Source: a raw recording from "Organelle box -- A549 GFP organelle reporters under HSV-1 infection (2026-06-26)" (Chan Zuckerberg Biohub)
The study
Live human A549 lung adenocarcinoma cells, each well carrying one GFP-tagged organelle marker, are left uninfected or infected with mCherry-tagged herpes simplex virus 1 (HSV-1) at MOI 3 and imaged on a spinning-disk confocal.

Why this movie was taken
It is one of 32 infected fields (wells B2, C2) filmed with this marker, alongside 9 uninfected fields (well A2), collected to follow organelles during infection; nobody chose it for what it shows. This field is from infected well C2. Top left: GFP-tagged H2BC21, a chromatin marker (maximum projection, which may not span the cells' whole depth). Top right: label-free phase, one plane. Bottom left: viral mCherry, which fills infected cells, one plane. Bottom right: Hoechst (DNA), one plane. Seven frames, at 0, 3, 6, 9, 12, 15 and 18 h after virus was added; 0.352 µm per pixel. Fluorescence is reduced in size, with gamma 0.7 and fixed contrast; the brightest parts can saturate. Bleaching, drift and focus are uncorrected. Cells can move, divide or detach unseen between frames. Fields of one well may overlap.

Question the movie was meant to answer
Do chromatin distribution, nuclear shape, cell shape and the viral mCherry signal change over 18 h after virus addition, and if so, when and in which cells?

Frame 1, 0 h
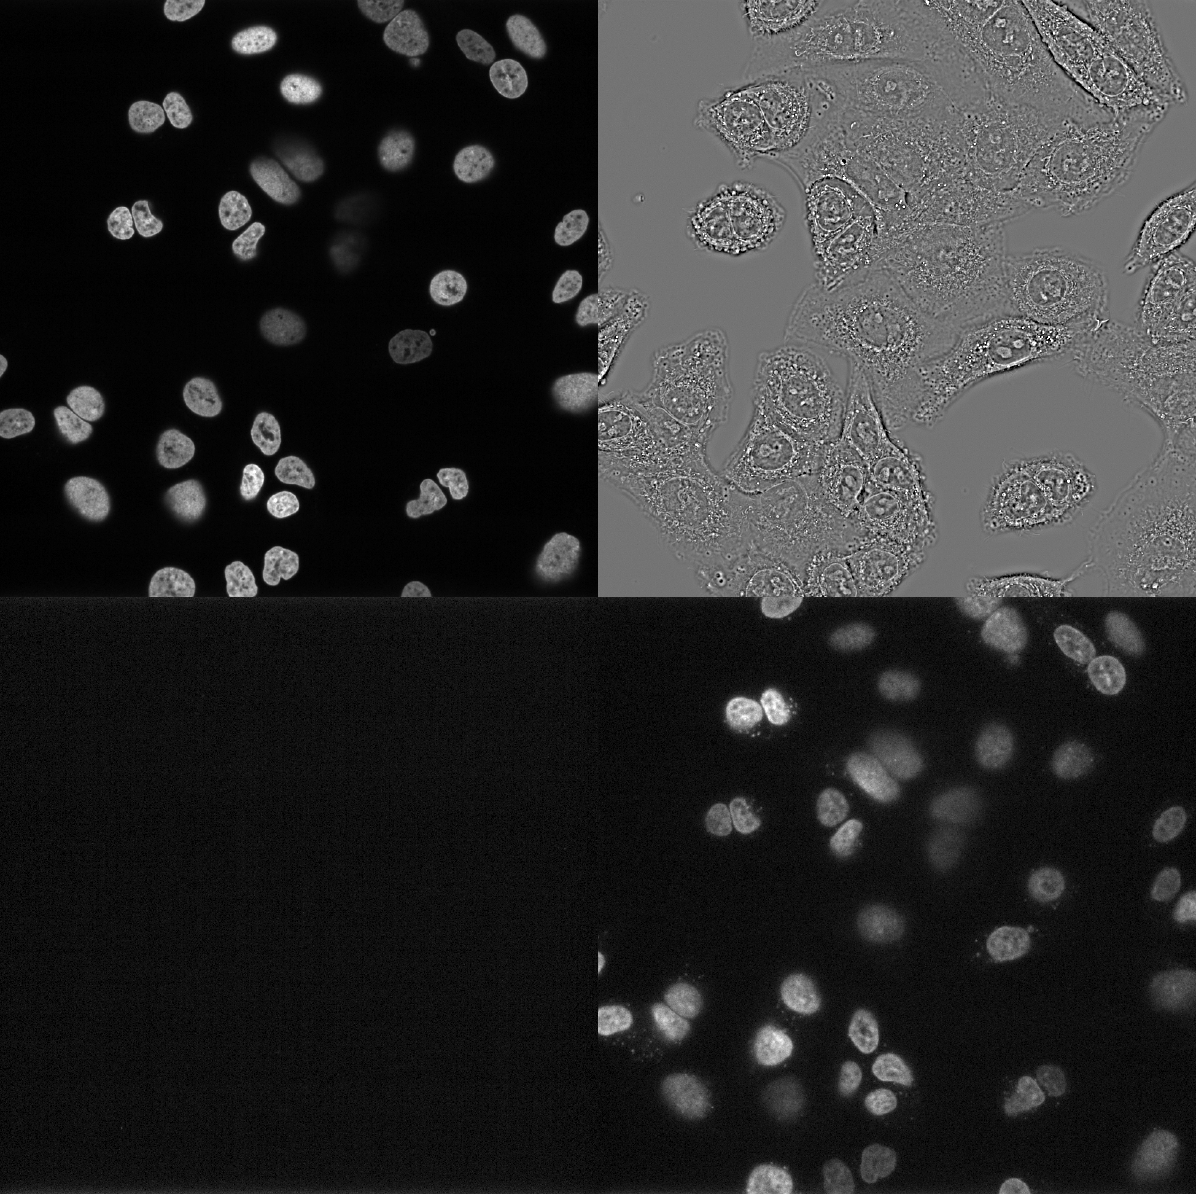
These A549 cells, an epithelial line from a lung adenocarcinoma, carry their DNA wrapped on histones, and GFP-H2BC21 (an H2B) marks that chromatin in the living nucleus. HSV-1 is known to deliver its genome through nuclear pores, then transcribe and copy it inside the nucleus in replication compartments that crowd host chromatin toward the nuclear rim. The experiment asks whether and when that takeover shows in H2B and Hoechst, in cell shape, and in mCherry, which the cell can make only once viral genes are being expressed.

At 0 h the cells still look like an undisturbed culture. mCherry is at background everywhere, as expected if virus has only just been added; this cannot tell us which cells will become infected. H2B fills smooth oval or indented nuclei with fine texture, interrupted by dark gaps that match the nucleoli seen in phase, and Hoechst largely agrees. Most cells are flat and spread in loose islands, while a few compact pairs stand apart. Many nuclei lie side by side, probably sisters from recent divisions, though no condensed mitotic chromosomes are evident. H2B brightness varies between cells, probably through differing expression and, for blurred nuclei, focal height. Small Hoechst specks outside some nuclei are probably dye held in vesicles.

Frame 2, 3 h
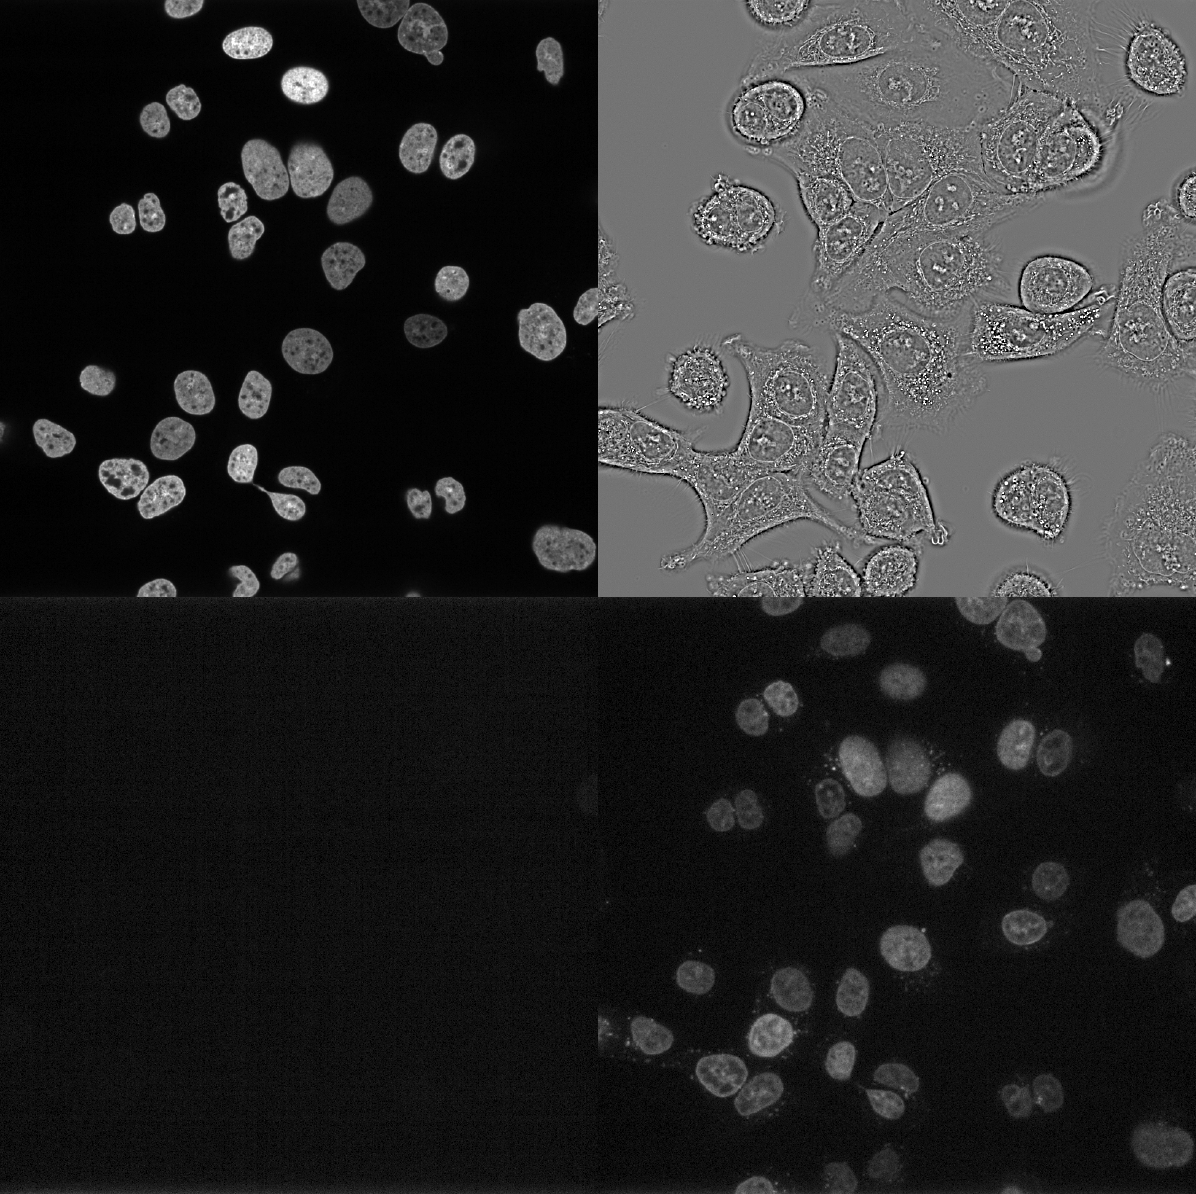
The cells are pulling in their edges before mCherry gives any clear sign of infection in most of them. In phase, several spread cells have become compact or rounded, some with fine retraction fibres, and gaps have opened within the islands, so cell-covered area falls from about 68% to 62%. Uninfected fields do the opposite over the same 3 h, spreading from about 50-54% to 57%, so ordinary motility is an unlikely cause. Loss of adhesion and actomyosin contraction after virus addition could explain the retraction, but exposure to the inoculum itself is not excluded. mCherry stays at background, apart from a faint signal that fills a rounded cell on the right edge, probably the first viral expression.

H2B now shows more discrete round gaps, large in a few nuclei. Some are nucleoli, which leave similar gaps in uninfected nuclei; others could be early replication compartments, but sharper focus in many nuclei prevents calling this chromatin remodelling.

Two bright neighbouring nuclei in the lower island are now joined by an H2B thread, the lower drawn to a point. They are probably sisters whose incompletely separated chromatin is being stretched as they move apart, a division defect common in cancer lines rather than evidence of virus.

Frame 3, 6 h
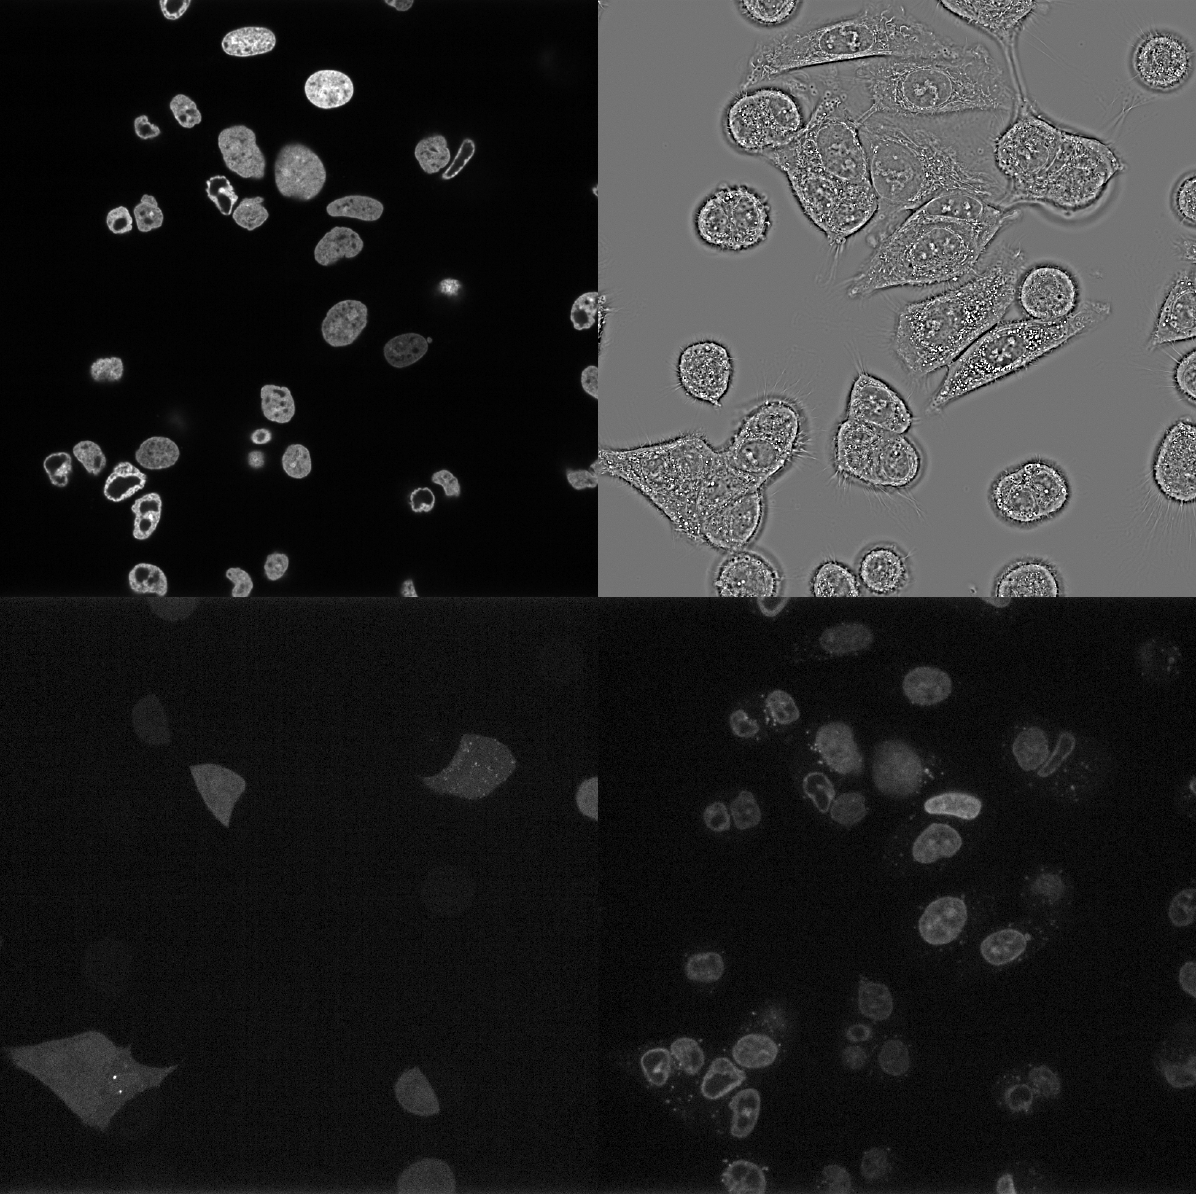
HSV-1 is now remodelling nuclei, but not in step across the culture. In several cells H2B has withdrawn to a bright, irregular rim around a large void, and Hoechst shows the same rim, so host DNA has moved along with the histone. The best explanation is replication compartments enlarging and pressing chromatin outward; in other cells, H2B is displaced to the nuclear periphery as these compartments grow [PMC6832731]. The nuclei with the largest gaps at 3 h lie where some of these rings are now, so those gaps were probably early compartments rather than only nucleoli.

Most clear rings sit in mCherry-positive cells, so viral gene expression and chromatin displacement go together. Some hollowed nuclei, such as one in the compact pair at left, have no more than a trace of mCherry, so the visible reporter may lag. Adjacent nuclei diverge: one is ringed in a positive cell, its neighbour textured in a dark one. Differing genome dose or timing could explain this. The 3 h signal at the right edge has brightened, supporting early expression.

More cells are rounded, including mCherry-dark ones, while central cells stay spread. The H2B thread is gone. Two small H2B bodies nearby, one with its own rim in both H2B and Hoechst, lie inside a thick, rounded cell with an intact outline, so they are more likely partial views of nuclei than fragments.

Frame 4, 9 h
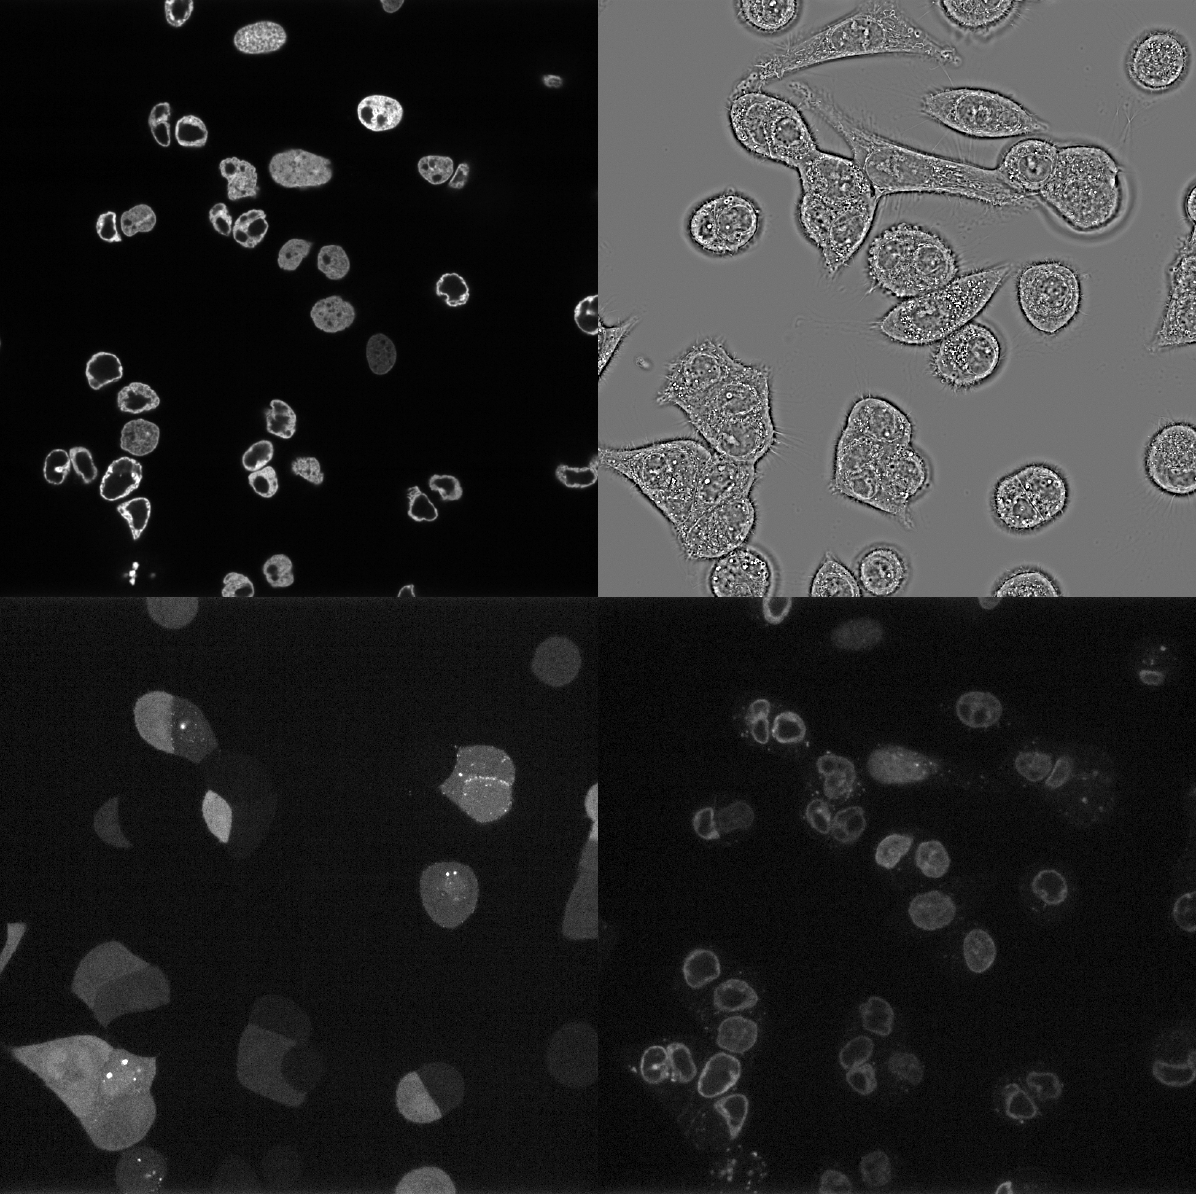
HSV-1 has now hollowed out nuclei across much of the culture, and viral expression has spread to about half of the cell-covered area, from about 15% at 6 h. Many more nuclei carry H2B and Hoechst as a thin rim around one large void, as expected if replication compartments keep enlarging. The ringed cell in the compact pair at left, barely above background at 6 h, is now clearly mCherry-positive, supporting a reporter lag. The bright upper nucleus has also opened voids with no mCherry. The order is not fixed, though: the small rounded cell in the lower central group is faintly mCherry-positive while its nucleus shows no large void in the imaged planes.

The central cells have shrunk and mostly rounded while staying textured and mCherry-dark, so shape change does not require visible compartments. mCherry has gathered in puncta and along one contact in the upper-right pair, perhaps viral material there if the tag sits on a virion protein.

A rounded cell at the bottom of the lower-left island, voided at 6 h, now shows only dense H2B fragments and Hoechst specks, probably nuclear breakdown. Its outline is still round and it now carries diffuse and punctate mCherry, so it expressed viral genes and its nucleus failed before the cell lost its contents.

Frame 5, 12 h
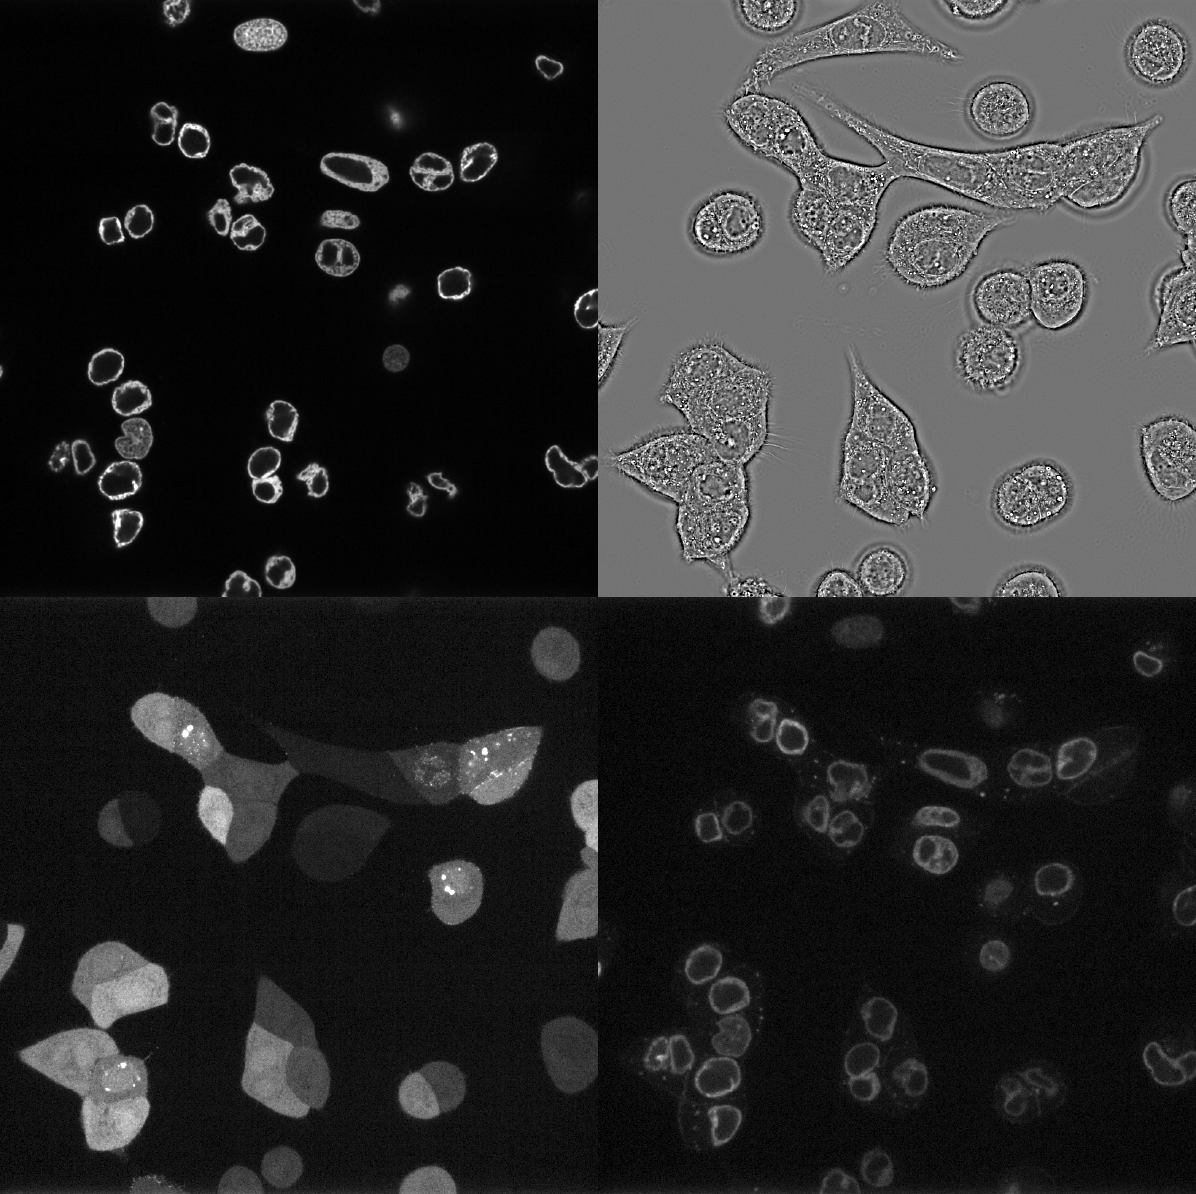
HSV-1 takeover has reached most of the late cells, so the earlier mosaic now looks largely like staggered timing. The long central cell, textured and mCherry-dark at 9 h, now has a large void edged by H2B and Hoechst and faint mCherry. It is still spread, so rounding is not needed for compartments to form. The teardrop below it holds two nuclei, both with voids, larger in the lower one, and weak mCherry. These nuclei lay in separately outlined cells at 6 h, so the teardrop is probably two closely pressed cells rather than one binucleate cell. The second nucleus of the left compact pair has become a thin ring as faint mCherry appears.

Older infections have brightened. mCherry puncta have grown and, in some cells, lie over or around the nucleus, perhaps viral assemblies. Some rims are crumpling. At the lower edge, where the nucleus fragmented, a cut-off granular, blebbed cell body remains without visible H2B but with diffuse mCherry, consistent with a dying cell that has not yet emptied.

The top spread cell and a cleft nucleus in the lower-left island remain textured without clear mCherry. The upper spindle cell that opened voids at 9 h has rounded up, still mCherry-dark. It and two other dark rounded cells show dim or blurred H2B, probably partly out of focus; condensation cannot be excluded.

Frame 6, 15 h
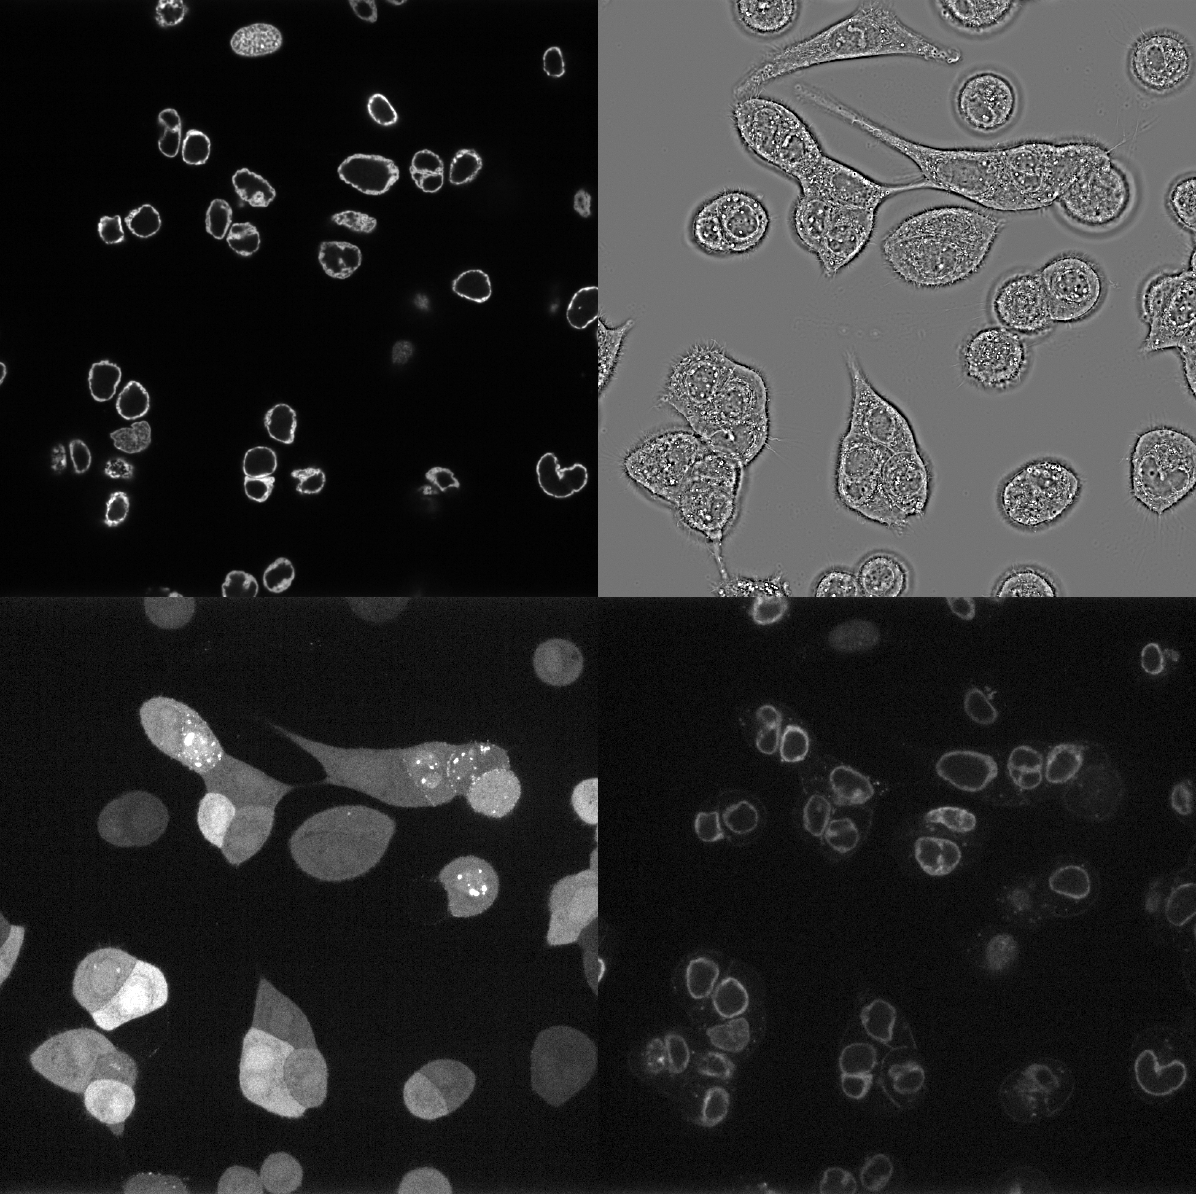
HSV-1 infection is now consolidating as the late cells catch up in viral expression. The long central cell and the teardrop have brightened clearly in mCherry, and the teardrop has drawn in its tail. The sharp mCherry step between the long cell and its neighbour is gone, and the step within the left compact pair is much reduced. Independent catch-up could do this, but so could membrane fusion driven by viral glycoproteins, which would let mCherry mix. Contact lines still show inside the compact pair, the long cell's contact and the teardrop, which favours separate cells.

In the lower-left island, H2B in the punctate cell shows only a small speckled patch where a wide ring stood, but Hoechst still outlines a hollow nucleus. This is more likely a grazing view of the shell than a collapsed nucleus. One cell at the right end of the central group has rounded up, and puncta have multiplied around several nuclei.

The upper dark rounded cell now shows a sharp H2B and Hoechst ring, so its earlier blur was focal rather than condensation. It remains mCherry-dark although the single Hoechst plane cuts cleanly through its nucleus, so focus is a poor explanation for the missing reporter. The top spread cell keeps textured chromatin without clear mCherry, so it is either uninfected or stalled early.

